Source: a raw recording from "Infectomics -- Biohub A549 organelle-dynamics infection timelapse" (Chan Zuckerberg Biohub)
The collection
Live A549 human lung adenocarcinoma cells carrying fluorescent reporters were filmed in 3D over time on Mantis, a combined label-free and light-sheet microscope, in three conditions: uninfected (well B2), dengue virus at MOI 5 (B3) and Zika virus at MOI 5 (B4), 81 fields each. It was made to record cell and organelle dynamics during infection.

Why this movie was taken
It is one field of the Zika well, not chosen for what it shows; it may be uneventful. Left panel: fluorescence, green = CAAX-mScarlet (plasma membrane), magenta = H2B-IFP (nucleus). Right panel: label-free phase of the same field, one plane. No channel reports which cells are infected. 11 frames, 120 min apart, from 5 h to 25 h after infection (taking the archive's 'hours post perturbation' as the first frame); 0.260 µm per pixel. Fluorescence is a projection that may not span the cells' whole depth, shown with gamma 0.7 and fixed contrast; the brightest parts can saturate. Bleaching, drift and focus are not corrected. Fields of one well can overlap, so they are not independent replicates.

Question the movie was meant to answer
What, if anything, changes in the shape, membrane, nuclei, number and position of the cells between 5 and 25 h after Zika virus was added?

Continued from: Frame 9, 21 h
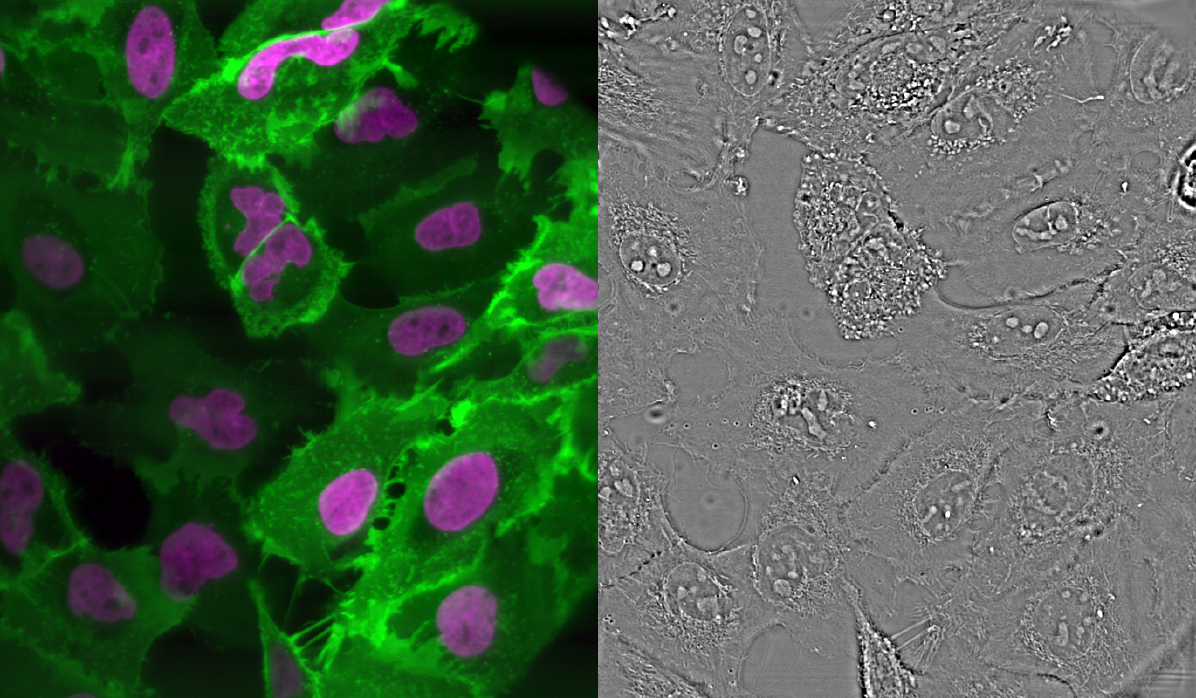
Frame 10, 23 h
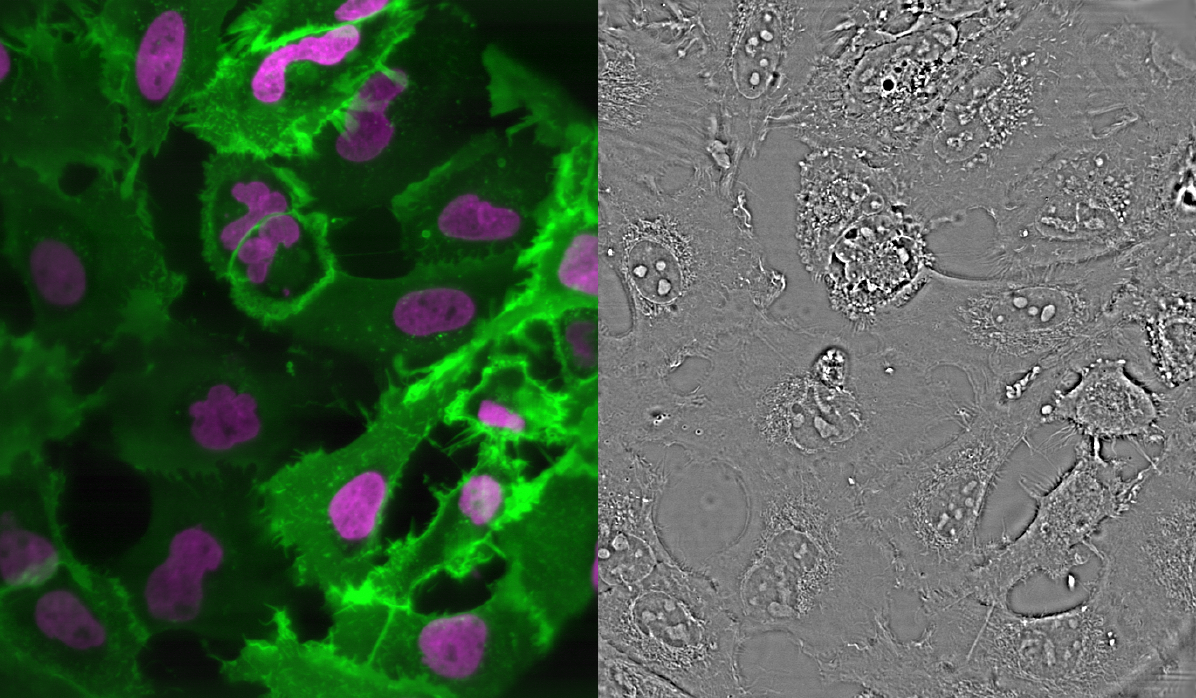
The population is still dividing at 23 h. One of the two separating CAAX-bright cells has most likely divided, its large nucleus replaced by two small ones about 22 µm apart in compact, granular cells. One daughter's chromatin is still a short bar, fitting recent telophase, and fibres hold both to the substrate. As the parent rounded and lost its spread margin, the gap beside its neighbour probably widened. Contraction of two cells that moved in is less likely.

The upper pair is worsening. The lower sister has rounded and filled with coarse, dark-rimmed vesicles, and its nucleus has shifted against its sister's. A tiny H2B-positive body, like those near this pair since 17 h, is probably a micronucleus. The CAAX boundary persists but now arcs over the nuclei, suggesting that the cells overlap. This could be early death, but the chromatin is not clearly condensed. Nearby, the CAAX-bright cell with the long curved nucleus has also gained large dark vacuoles in its perinuclear zone while still spread, another possible sign of stress.

The central nucleus, lobed since 21 h, is now rosette-like with nucleoli still visible, so it is in interphase rather than mitosis. The spindle-shaped cell has left its site, fate unknown. Zika cannot be assigned as a cause.

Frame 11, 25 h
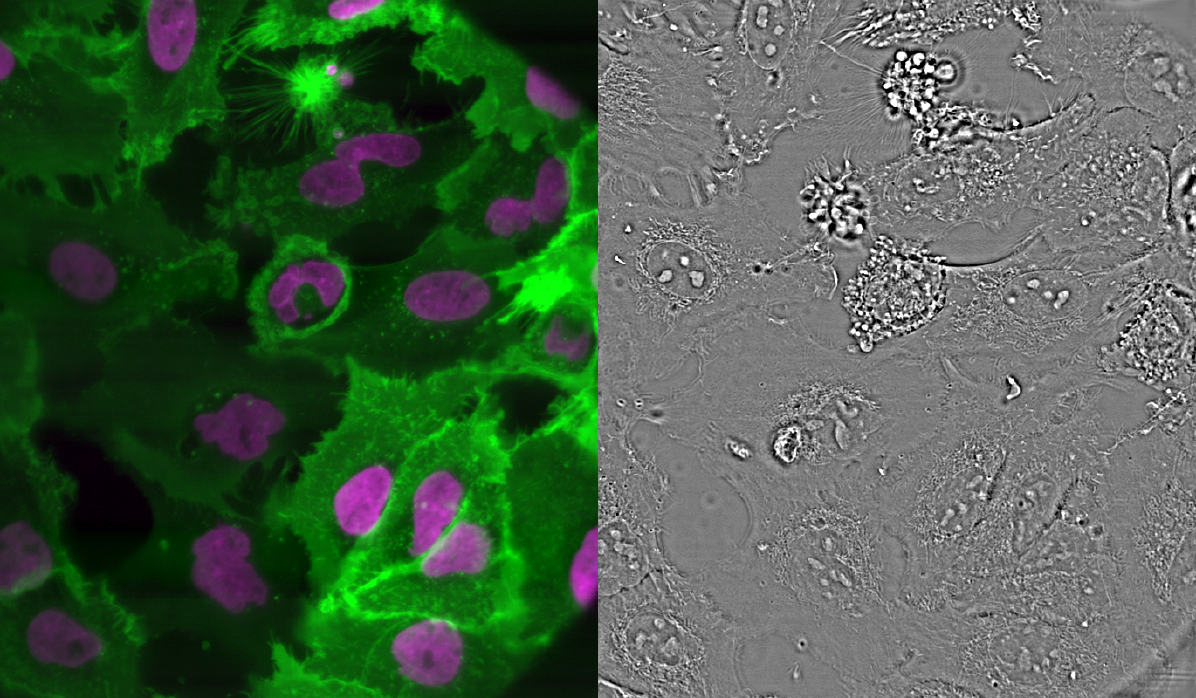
Cell death has become clearer while other cells still complete division. The CAAX-bright cell near the top with the long curved nucleus, vacuolated at 23 h, has collapsed into a dense membrane mass with radiating retraction fibres, small H2B fragments and a cluster of blebs in phase. This fits apoptosis, with actomyosin-driven blebbing and nuclear breakup.

The granular pair has probably lost a cell too: blebbed, CAAX-poor remains without a visible nucleus lie at the upper sister's site. The compact survivor has a C-shaped, lobed nucleus. At 23 h I flagged the lower sister as failing, but the upper one probably died, though their identities are uncertain.

Two spread cells beside them now have nuclei drawn out into dumbbells, with no sign of mitosis, and the central nucleus stays lobed. Interphase nuclei are therefore deforming, as a perinuclear replication compartment or altered cytoskeletal tension could cause.

The recent daughters have re-spread, their nuclei enlarging about 12 µm apart across a CAAX border, which supports division at 23 h.

Zika can cause apoptosis in A549 cells, but wild-type cells at low dose survived six days and died only when RIG-I was removed (PMC7349056), so 25 h would be early, although MOI 5 could hasten it. Without an infection marker, stress or faulty division remain possible for each cell.

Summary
A549 cells form a motile, proliferating epithelial population. Actin-driven margins and turnover of adhesions move the cells, and mitosis rounds them up on retraction fibres before daughters re-spread. At 5 h the cells were mostly flat with smooth nuclei, and one was probably in mitosis. That cell and the bright-H2B cell near the top probably divided by 7 h. A further cell rounded by 9 h, and two spread cells with its full H2B content replaced it by 11 h, when a broad neighbour had also divided. About four more divisions probably fell between 13 and 15 h, and another by 23 h, although none was caught cleaving. Most daughters flattened within two to four hours.

Not every cell recovered. One upper pair stayed compact, granular and lobed from 15 h. A flat cell became apoptotic between 17 and 19 h. By 25 h a long-nucleus cell had collapsed into blebs and H2B fragments, and the granular pair had probably lost a member. From 21 h several spread cells' nuclei became lobed or dumbbell-shaped without division.

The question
The movie answers partly. Nuclei rose from about 14 (5 h) to roughly 21 (15–17 h), then held near 20 as division slowed and cells died. Cells changed position and contacts throughout and filled gaps mainly up to 17 h. CAAX remained at cell borders, with local ruffles, retraction fibres and dense membrane in collapsing cells. Probable deaths appear at 19 and 25 h.

Other fields help with cause. In three Zika fields, clearly indented or lobed nuclei rose from about 9% of nuclear outlines (5–11 h) to 38% (19–25 h); in three uninfected fields they stayed near 15%. Late, rough-textured dying cells were also more frequent in the Zika fields, but occurred without virus. This favours an infection effect on nuclear shape at population level, but each condition is one well, the same cells are counted repeatedly, and no marker shows which cells are infected.

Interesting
1. Coarse granularity may precede death. The long-nucleus cell looked flat at 15 h, had coarse perinuclear texture at 21 h and large dark vacuoles at 23 h, and collapsed by 25 h. This could be ER remodelling or general stress. Confidence is low to moderate, from one cell; another cell died at 19 h with no such warning two hours earlier. Faster imaging with ER, caspase and Zika NS-protein markers would test it.

2. Re-spreading varies between daughters. Most flattened, but the upper pair stayed compact for about ten hours, and probably one died. Their probable parent already had a micronucleus-like body at 5 h, and a compact, granular cell with a lobed nucleus persists in an uninfected field too, so chromosome instability may suffice. Lineage tracking every few minutes, with centromere and infection labels, would help.

3. Nuclei lobe in two ways. Post-mitotic lobing peaks at 15 h and often reverses, whereas late lobing arises in interphase and is commoner with Zika. Zika's ring-shaped ER compartment beside the nucleus (PMC13517270) or altered cytoskeletal tension could cause it. I am moderately confident of the difference. Replicate wells with lamin and viral RNA staining would separate these causes.

